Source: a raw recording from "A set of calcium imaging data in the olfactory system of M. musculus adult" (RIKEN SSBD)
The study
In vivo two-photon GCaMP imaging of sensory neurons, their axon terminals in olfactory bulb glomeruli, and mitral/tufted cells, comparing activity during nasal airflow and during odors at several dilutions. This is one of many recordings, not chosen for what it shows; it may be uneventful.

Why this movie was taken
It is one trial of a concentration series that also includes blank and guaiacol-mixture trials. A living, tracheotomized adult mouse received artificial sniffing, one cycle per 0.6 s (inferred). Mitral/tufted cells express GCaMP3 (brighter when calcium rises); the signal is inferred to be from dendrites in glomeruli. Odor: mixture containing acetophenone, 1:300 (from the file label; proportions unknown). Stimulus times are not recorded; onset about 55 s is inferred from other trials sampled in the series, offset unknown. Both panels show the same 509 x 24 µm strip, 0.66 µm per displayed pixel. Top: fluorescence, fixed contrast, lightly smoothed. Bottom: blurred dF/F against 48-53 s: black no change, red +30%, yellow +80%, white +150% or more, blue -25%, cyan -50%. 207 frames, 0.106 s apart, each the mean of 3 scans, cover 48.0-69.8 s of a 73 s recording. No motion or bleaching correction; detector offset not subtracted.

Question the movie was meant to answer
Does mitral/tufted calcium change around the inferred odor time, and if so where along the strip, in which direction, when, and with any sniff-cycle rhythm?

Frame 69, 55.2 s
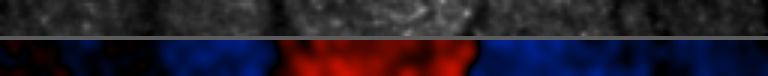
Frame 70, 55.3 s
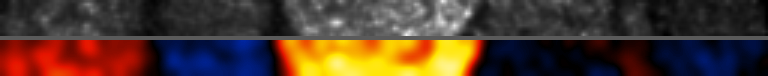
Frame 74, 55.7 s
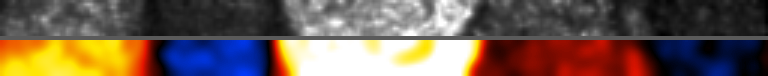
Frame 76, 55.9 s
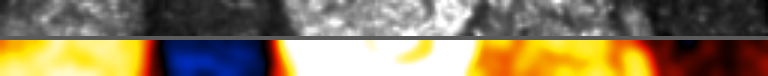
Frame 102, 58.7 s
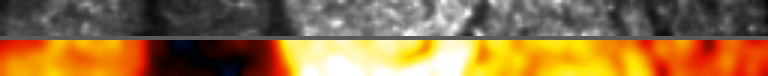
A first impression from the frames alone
Second glomerulus is suppressed at onset, excited in mid-odor and suppressed again at the collapse. Seen: the second patch falls about 15% as its neighbors are excited and loses a sniff pulse due near 55.5 s. It then recovers through growing pulses, to about +30% at 60.8 s, while its neighbors are still active. From 61.4 s it falls again to about -16% while they are collapsing. Established: periglomerular and short-axon cells can suppress tufts. Inference: neither steady inhibition nor inhibition proportional to neighboring output gives a dip at both transitions. A slow excitatory drive that builds and then stops, added to inhibition that outlasts it, could. Light scattered from the central patch may contribute, since the second patch is brighter toward that border, but the central signal was declining while these pulses grew.

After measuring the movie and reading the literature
Strong odor silences, then revives, one glomerulus
One spot in a mouse's smell centre is quieted when a strong odor arrives and climbs back through growing sniff-timed pulses while the odor lasts (2 of 2 strong-odor trials, 0 of 2 weaker ones), and in one of those two it clearly drops again when the odor response ends.

The cause cannot be tested here: there is one glomerulus in one mouse, one blank, no same-dose repeat, no receptor-terminal movie and no drug. What can be tested is the signal, and it is there. In the 1:300 acetophenone-mixture trial the second glomerulus falls about 13% as its neighbors light up, recovers through growing sniff pulses to a cycle mean of +19% (peak +29% at 60.8 s), and falls again to -14% as they collapse. Each dip is about six baseline SDs. Movement is 0.2 pixel or less.

Scattered light was the first reader's main worry. Subtracting the mean of both dark gaps does remove most of the late excitation, the rise is larger toward the bright central patch, and pulse phase shifts by up to 21 degrees toward the neighbors. So amplitudes are contaminated. But a measure of patch 2's own fine texture, which smooth light added in a control does not change, shows -38%, then +49%, then -48%, with the same signs in each half of the patch. Scatter is therefore not the cause of the sequence.

The other trials separate its parts. The onset dip occurs in 4 of 4 odor trials at similar size and not in the blank. The late rise occurs in 2 of 2 trials at 1:300 and 0 of 2 weaker ones, which stay suppressed. The second dip is the weak element: clear in 1 of 2 strong trials, ambiguous in the other (mean at baseline, texture -24%), and the blank also falls at that time (texture -17%). The blank's sustained 2-10% step, presumably an airflow change, accounts for part of the rise; after subtraction the main sequence is -23%, +13%, -12%.

The best-supported account is early suppression of similar size at the doses tested, plus a weak drive recruited at the strong dose and building over sniffs. Fading inhibition from adapting neighbors may help, but a model with inhibition only predicts continued suppression late and no offset dip. The first reader's inhibition that outlasts the drive remains possible; the Gua2700 rebound does not support it at that dose. Suppression arising in receptor neurons is not excluded.

Both ingredients are in print: glomeruli suppressed at low and excited at high concentration (PMC11908152), and slow responses recruited by high concentration (PMC8059884). I did not find them in sequence within one trial, but the search was short, and the likely source paper, whose figure label this file carries, could not be read. This is a new example of a known kind, with an unreplicated second dip.

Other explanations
1. Scattered or out-of-focus light as the cause of the rise: 0.02. For: larger rise on the central side; two-gap subtraction removes most late excitation; pulse phase shifts slightly toward neighbors. Against: the texture measure, unaffected by injected smooth light, still rises in 2 of 2 strong trials and in both halves of the patch; similar neighbor light gives no rise in 2 of 2 weaker trials. Scatter does bias the amplitudes.
2. Pure release from lateral inhibition as neighbors adapt: 0.1 as sole cause, plausible contributor. For: the left patch (Acp300) and the central patch (Gua300) fade most. Against: inhibition-only fits (R2 0.44 or less) predict -0.12 and -0.23 late where +0.19 and +0.06 were seen, and predict no offset dip. The fits see only four patches and their patch 2 trace is not scatter-free, so unseen sources are not excluded.
3. Airflow step when the valve opens: 0.04 as sole cause; likely contributes to the rise and to the fall at the end. Against: no onset dip and no growing trend in the blank, and it cannot give the dose difference.
4. Suppression in receptor neurons rather than the bulb: about 0.35 that it contributes to the dip; not testable here.
5. Motion or focus: below 0.02; shifts 0.2 px or less.
6. Processing of the raw data: the three-scan averaging and the strip excerpt cannot create dips lasting over 1 s or a 5 s rise. The color panel's blur and unsubtracted offset shrink amplitudes (about half the gray-panel scale) but the gray panel shows the same sequence. A single imaging plane means light from above or below cannot be fully excluded.

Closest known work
Nearest: PMC11908152 (passages opened). Mitral/tufted glomeruli in awake mice, acetophenone among the odors; 92 'decreasing-increasing' glomeruli suppressed at lower and excited at the highest concentration. Same: the dose-dependent switch. Different: here it also unfolds within a trial over about 5 s.
PMC8059884 (passages opened): slow facilitating, adapting, suppressive and biphasic glutamate and calcium patterns in mitral/tufted dendrites; high concentration recruits slowly increasing responses in weakly responsive glomeruli; calcium suppression nearly always accompanied by glutamate suppression. Same: slow drive at high dose. Different: dip-rise-dip is not in the passages read.
PMC7335155 (passages opened): widespread antagonism in receptor neurons; inhibitory responses seen in glomeruli. A peripheral route to suppression.
PMC6597857 (abstract only): artificial inhalation; related preparation.
Left as new: the two known behaviors in sequence in one glomerulus within one trial (2 of 2 strong trials), and a second dip (1 of 2).

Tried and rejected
Gap-based scatter correction (left gap keeps dip-rise-dip; two-gap mean nearly removes the late excitation). Texture projection with an injected-light control (scatter rejected as cause). Inhibition-only model with four neighbor patches and lags of 0-2 s (fails late and at offset). Drift registration (none). Sniff-phase comparison (patch 2 keeps its own phase to within 21 deg). Blank subtraction (reduces the rise, keeps the order). In Gua2700 odor-time pulses are too weak for a texture or phase test. The blank's gray panel has a different brightness scale, so only relative changes were compared.

